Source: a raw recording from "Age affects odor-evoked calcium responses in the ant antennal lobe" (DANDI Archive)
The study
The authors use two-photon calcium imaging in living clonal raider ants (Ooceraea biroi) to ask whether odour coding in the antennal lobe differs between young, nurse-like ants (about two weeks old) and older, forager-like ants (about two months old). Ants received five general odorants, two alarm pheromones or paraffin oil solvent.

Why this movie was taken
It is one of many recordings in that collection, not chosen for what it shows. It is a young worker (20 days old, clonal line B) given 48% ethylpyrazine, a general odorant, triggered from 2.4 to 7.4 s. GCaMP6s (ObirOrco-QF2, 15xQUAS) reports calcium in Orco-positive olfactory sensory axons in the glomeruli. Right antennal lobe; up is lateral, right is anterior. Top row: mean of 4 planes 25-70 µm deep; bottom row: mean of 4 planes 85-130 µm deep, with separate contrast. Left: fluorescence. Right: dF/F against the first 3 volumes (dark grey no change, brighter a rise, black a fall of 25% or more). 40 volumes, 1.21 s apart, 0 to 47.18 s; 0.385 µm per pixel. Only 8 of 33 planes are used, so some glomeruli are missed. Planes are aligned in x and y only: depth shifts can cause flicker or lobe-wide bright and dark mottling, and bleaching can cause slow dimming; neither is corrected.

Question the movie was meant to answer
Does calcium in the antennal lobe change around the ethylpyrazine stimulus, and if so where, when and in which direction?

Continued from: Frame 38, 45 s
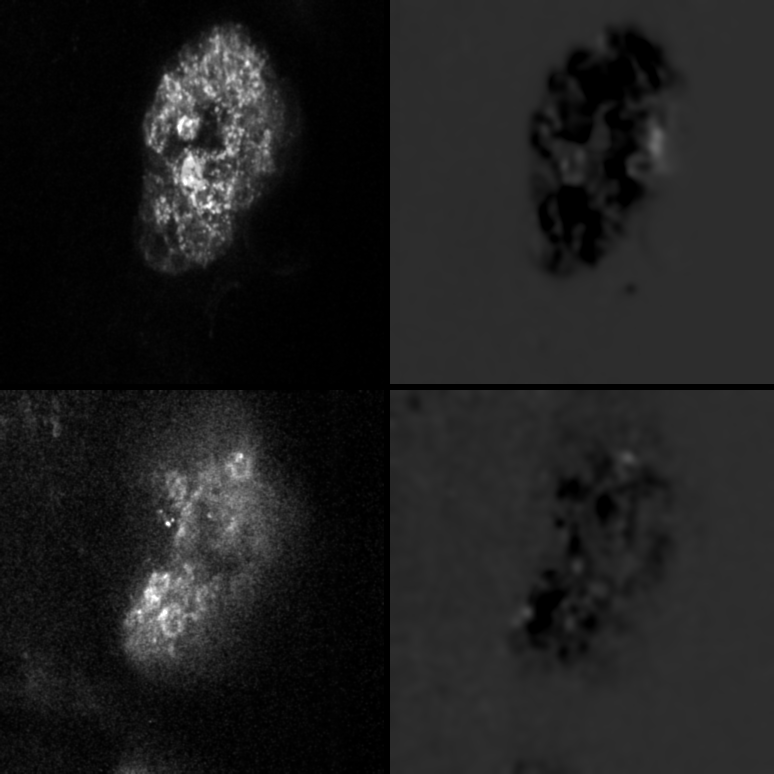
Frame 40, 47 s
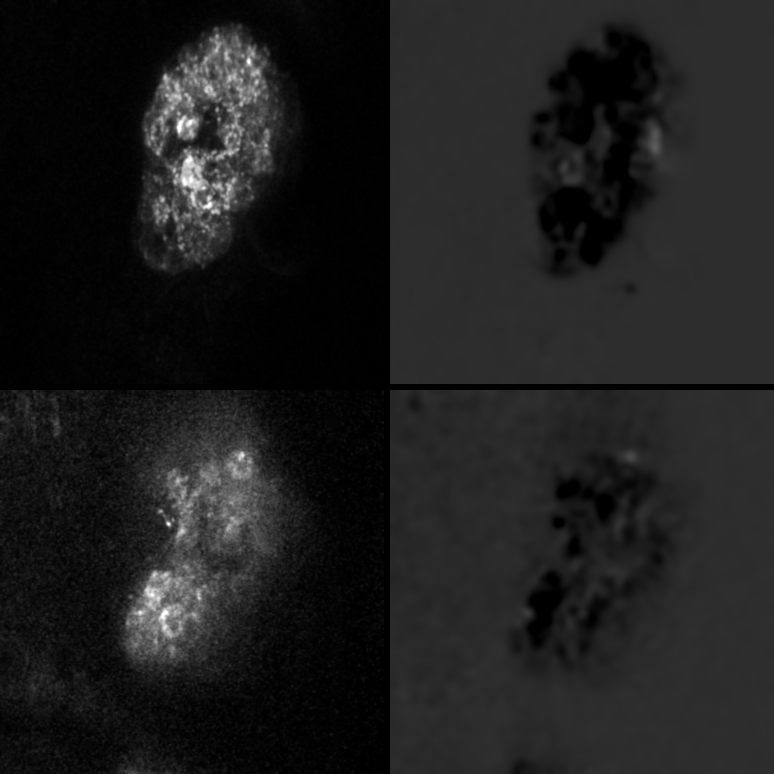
The antennal lobe has settled close to its position before the 42 s shift, and the recording ends with its axon terminals still about 22% below their resting signal in the shallower planes, 40 s after the trigger ended. The two central shallow glomeruli stay compact. Small movements continue: the medial fibre fades by 47 s, and the spot outside the lobe weakly returns at 46 s and is lost again. The shallow medial losses become more solid and the deeper rings soften. A similar, slow, lobe-wide decline occurs in this ant with propionic acid, so most of the dimming is probably bleaching and slow drift rather than inhibition by ethylpyrazine.

The anterior rise has weakened to about 20% but survives. It began during the odour, peaked soon after, and recurs in the same place in this ant's second ethylpyrazine recording, but not with propionic acid. With the posterior shallow patch and the deeper medial glomerulus, it is probably a sparse, slowly decaying excitatory response. Similar drift in both ethylpyrazine recordings could still account for part of it. Depth-corrected data and solvent trials would settle that, and unsampled planes may hold further responses.

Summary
Odours excite Orco-positive neurons in the antenna, and their spikes let calcium into axon terminals in antennal-lobe glomeruli, where GCaMP6s reports it. Each glomerulus generally collects axons sharing one receptor, so an odour is coded by which glomeruli respond. At 0 s the terminals were at rest. The lobe then dimmed slowly and broadly, beginning before ethylpyrazine (2.4–7.4 s) and continuing to the end. Against this, a patch at the anterior shallow edge rose from about 6 s to about 45% by 11 s and was still about 20% up at 47 s. A posterior shallow patch rose by about 20% by 10–11 s and faded by 27 s, and a deep medial glomerulus was raised from 10 to 24 s. Near 42 s the lobe shifted abruptly: the lateral central glomerulus became a ring and neighbouring structures changed. By 45–47 s it had largely sprung back. The slow dimming is probably bleaching and gradual drift; the 42–44 s change is movement; the focal rises are probably an odour response.

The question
Probably yes: calcium rose in a few places, with onsets between 6 and 10 s, and no inhibition can be shown. The anterior shallow patch is the best-supported site, followed by the posterior shallow patch and the deep medial glomerulus. In a second ethylpyrazine recording from this ant the same three places rise with similar onset, and the posterior patch fades on nearly the same course; with propionic acid all three dim. The anterior rise also does not follow the small flickers in sampled depth, and returns when the lobe returns after the 42 s shift. Its persistence is not evidence against a response, because in other ants of this study rises to ethylpyrazine and 3-hexanone also outgrew the trigger and lasted tens of seconds. The broad fall is not an answer to the odour: it began before the trigger and also occurs with propionic acid. Caution remains because fine texture changed partly alike in the two ethylpyrazine recordings from about 12 s, no solvent trial was compared, and most planes were not sampled.

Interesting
First, several glomeruli look like shells around dark cores, including a deep medial one at 15 s. Sensory axons may occupy the rim, leaving the core to other neurites, as in bees. I am fairly confident of the rings, less so of this explanation. Co-labelling sensory axons, projection neurons and synapses in a fine depth stack would test it.

Second, the anterior patch stays raised for about 40 s after the odour while the posterior patch fades within about 20 s. Their receptors may differ in how long they stay active, or odour may linger at the antenna. The difference is clear in this recording, its cause unknown. Recording spikes from the antenna while measuring odour concentration there would separate these.

Third, the lobe shifts at 42 s and largely returns by 45 s, so the living brain may be moved by muscle, gut or haemolymph pressure. I am confident of movement but guessing at its source; similar abrupt shifts occur in this ant's other recordings. Filming the mouthparts and abdomen during faster volumetric imaging could link it to a body movement.

